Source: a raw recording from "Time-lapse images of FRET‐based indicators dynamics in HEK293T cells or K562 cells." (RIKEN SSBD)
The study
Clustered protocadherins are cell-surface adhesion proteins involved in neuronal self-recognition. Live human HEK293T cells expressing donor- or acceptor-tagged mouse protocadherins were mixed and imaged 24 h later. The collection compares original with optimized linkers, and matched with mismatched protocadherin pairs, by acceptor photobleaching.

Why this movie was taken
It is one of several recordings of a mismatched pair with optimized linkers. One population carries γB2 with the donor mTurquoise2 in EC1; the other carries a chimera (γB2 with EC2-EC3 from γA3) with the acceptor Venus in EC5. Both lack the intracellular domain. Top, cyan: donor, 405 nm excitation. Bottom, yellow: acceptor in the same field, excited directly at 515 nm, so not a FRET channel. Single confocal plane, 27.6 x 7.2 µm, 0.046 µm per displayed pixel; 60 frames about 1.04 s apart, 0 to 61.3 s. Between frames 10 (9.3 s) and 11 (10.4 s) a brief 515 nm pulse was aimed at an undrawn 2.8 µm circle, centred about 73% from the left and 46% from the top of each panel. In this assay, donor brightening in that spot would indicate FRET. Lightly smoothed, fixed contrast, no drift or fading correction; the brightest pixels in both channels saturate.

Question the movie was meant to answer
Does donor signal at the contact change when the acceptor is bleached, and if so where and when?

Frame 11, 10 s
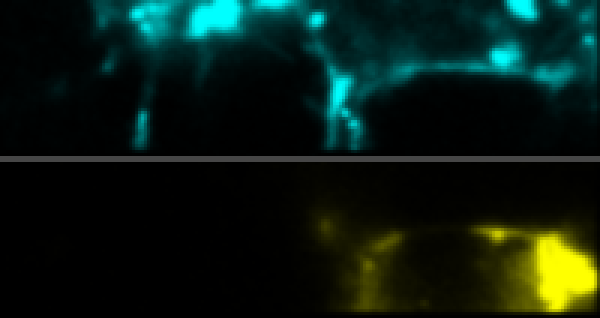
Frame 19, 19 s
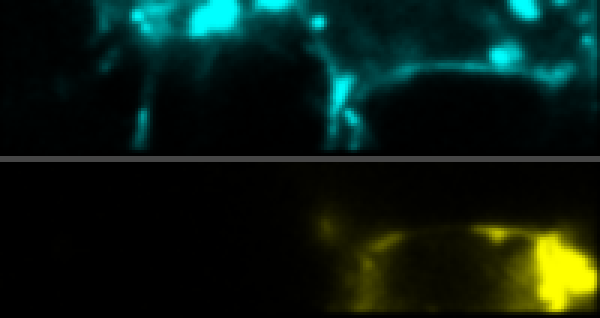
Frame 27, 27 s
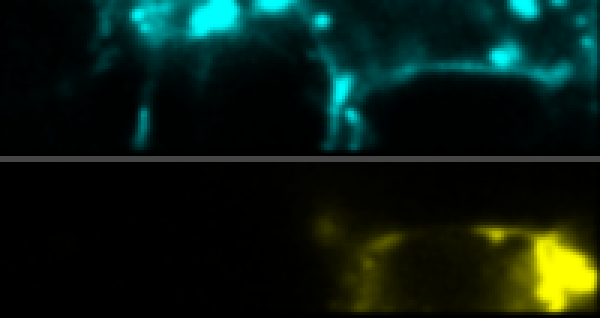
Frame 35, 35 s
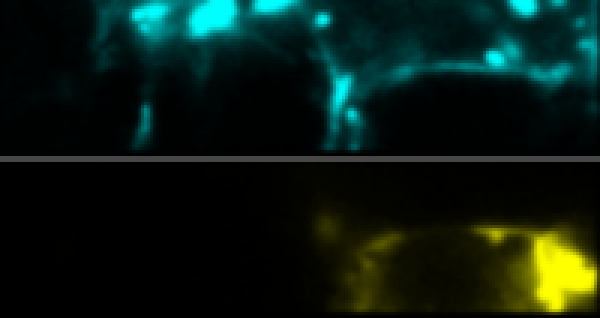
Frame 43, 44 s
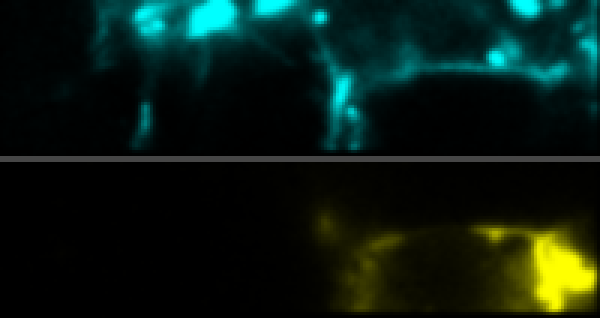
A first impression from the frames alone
The chimera at the contact barely exchanges for 50 s although it has no intracellular domain and shows no detectable trans FRET. The roughly 3 µm Venus gap keeps both edges and only a trace of signal to the last frame, while the haze behind it partly refills within about 10 s. A freely diffusing single-pass protein would normally blur the gap edges in this time. The notes find no donor dequenching here and report equally persistent gaps in matched pairs, so trans binding to γB2 is not the obvious tether. Inference: cis assembly on the acceptor cell's own membrane, crowding, or confinement in the cleft holds the chimera, so a protocadherin lattice could be static before or without partner recognition. Venus fading elsewhere in the cell could hide a small recovery.

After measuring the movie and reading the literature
Tailless protocadherin barely moves at a mismatched contact
A bleached hole in a tailless protocadherin at a cell contact stayed open for about 50 seconds in 6 of 6 movies and kept its edges unblurred in 4 of 6, including three of the four pairs that showed no clear sign of binding across the contact; what holds the protein there was not tested.

What is untested comes first: there is no bleached free membrane, unrelated membrane protein, untransfected-cell contact or cis mutant here, so no cause is shown.

What is seen: in the main movie the bleached Venus gap keeps about 7% of its haze-corrected signal for 50 s (85.0 before; 6.6, 5.5, 6.0 after), and its edges do not spread measurably. Diffusion fits with free fading give D near zero, tolerated up to about 0.003 µm²/s, even when the contact may shift sideways and fade unevenly. The first of these fits recovers simulated values from 0.003 upward, so the null is informative. It is not absolute: a mobile minority of 8%, up to 16%, is compatible.

The gap centre stays open in 6 of 6 movies. Edges stay put in 4 of 6: 3 of 4 mismatched and 1 of 2 matched. Against the claim, one mismatched (417_05) and one matched movie (330_03) spread at about 0.01 µm²/s, or have about a quarter mobile, and a shift did not explain it. That is still about tenfold slower than LI-cadherin in HEK293 contacts (0.124), a comparison between laboratories.

Matched pairs dequench by about 17% at the pulse, a clear step; mismatched ones by -3 to 1%. Yet a 2.8% step in 415_02 sits at the edge of its placebo range, and all four mismatched fade-corrected ratios exceed 1. Absence of detectable FRET is therefore not absence of contact across the cleft. The chimera shares EC1 and EC4 with γB2, and two of four mismatched contacts have correlated donor and acceptor enrichment.

The contrast with the haze is real but modest: 30% regained with tau 4.7 s, then a plateau, none deeper. It does not prove that surface chimera moves elsewhere, and the arm strips disagree with each other.

My inference is ectodomain assembly, cis and/or weak trans. The nearest paper opened shows that tailless γB4 makes an ordered, EC5-dependent array at HEK293 contacts while full-length γB4 does not. Losing the tail may thus favour immobility, which removes part of the first reader's surprise. Tailless E-cadherin, in contrast, leaves about a third immobile. What remains new is the live lack of exchange, at contacts with and without clear FRET. The source paper probably plots persistent Venus loss for a matched pair (Fig 2d caption) but I found no discussion of mobility, and ten searches found no FRAP of a clustered protocadherin, which is not proof of absence.

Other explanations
1) Weak or FRET-silent heterophilic trans binding as the main cause (about 25%). For: chimera shares EC1 and EC4 with γB2; donor-acceptor correlation along the contact 0.72 and 0.78 in two mismatched movies; in 415_03 Venus is 202 (gap stretch) or 115 (flank) against 20 on the arms; in 415_02 the donor gap stepped +2.8% (placebo sd 1.1%, largest placebo 3.1%), so slight FRET there is not excluded; fade-corrected gap/flank donor ratio was above 1 in 4 of 4 mismatched movies (1.016, 1.101, 1.031, 1.046). Against: correlations are 0.14 and -0.03 in the other two; part of the ratio is flank loss (417_05 flank fell 119.6 to 105.5 while its gap did not rise); the paper reports no FRET and segregation in aggregation assays.
2) Cleft confinement, crowding, cortical corrals or endogenous HEK293T partners (about 15%). For: a non-binding E-cadherin mutant is 31% immobile at junctions. Against: most of that mutant moves.
3) Equally slow on free membrane, so contact is irrelevant (about 10%, open). In 330_03 a bleached strip at an arm end rose 0.35 to 0.54 while the contact gap stayed 0.09-0.11, but it is broad and may be ER; the 415_03 arm did not rise (0.64 to 0.58).
4) Photodamage or crosslinking by the pulse (about 5%), untested.
5) Fading hides recovery: rejected for main by fits with free fading and a fading gradient.
6) No unbleached reservoir: rejected for main and 415_05, which have bright membrane on both sides.

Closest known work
Nearest: PMC11830823 (opened). γB4 without its intracellular domain forms an ordered EC5-dependent zigzag at HEK293 contacts. Same: tailless γB, same cell family. Differs: static EM, matched contacts, no FRAP found. Left as new: live lack of exchange, including at contacts without clear FRET.
PMC8593154 (opened): source of the movies; FRET only.
PMC3478510 (opened): LI-cadherin FRAP in HEK293 contacts redistributes fully, D 0.124; similar assay, opposite outcome.
PMC4728362 (opened): binding-dead and tailless E-cadherin about 30-35% immobile; same question, smaller effect, other cells.
PMC8901172 (opened, passages): strictly homophilic trans and promiscuous cis binding by SPR; no mobility found.
PMC4660814 (opened; no match for FRAP or mobility terms). PMC5106212 (abstract only): γ-Pcdh cis and trans structures.

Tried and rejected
Dismissing the spreading in 417_05 and 330_03 as cell movement: withdrawn, because a free-shift fit did not remove it; ridge distortion in other directions remains possible. Net-signal erf fit of the left edge in main: unstable (r1 above 1), not used. Arms as free-membrane control: cross-sections broad or one-sided, plasma membrane and ER not separable. Haze as proof of surface mobility: rejected, could be ER or out-of-focus membrane. Donor placebo sd for the main gap (0.108) is inflated by the late vesicle, so the flank comparison was used instead.
Projection, averaging and excerpting: single plane, every frame present, no projection. Smoothing and my 3-5 frame averages would blur edges, not sharpen them. The peak search within ±0.41 µm can pick up haze, which would mimic recovery rather than hide it. Bleaching through the depth means refill from above or below would also be slow, but unbleached membrane lies beside the gap in the same plane. The 50 s record cannot see slower exchange.

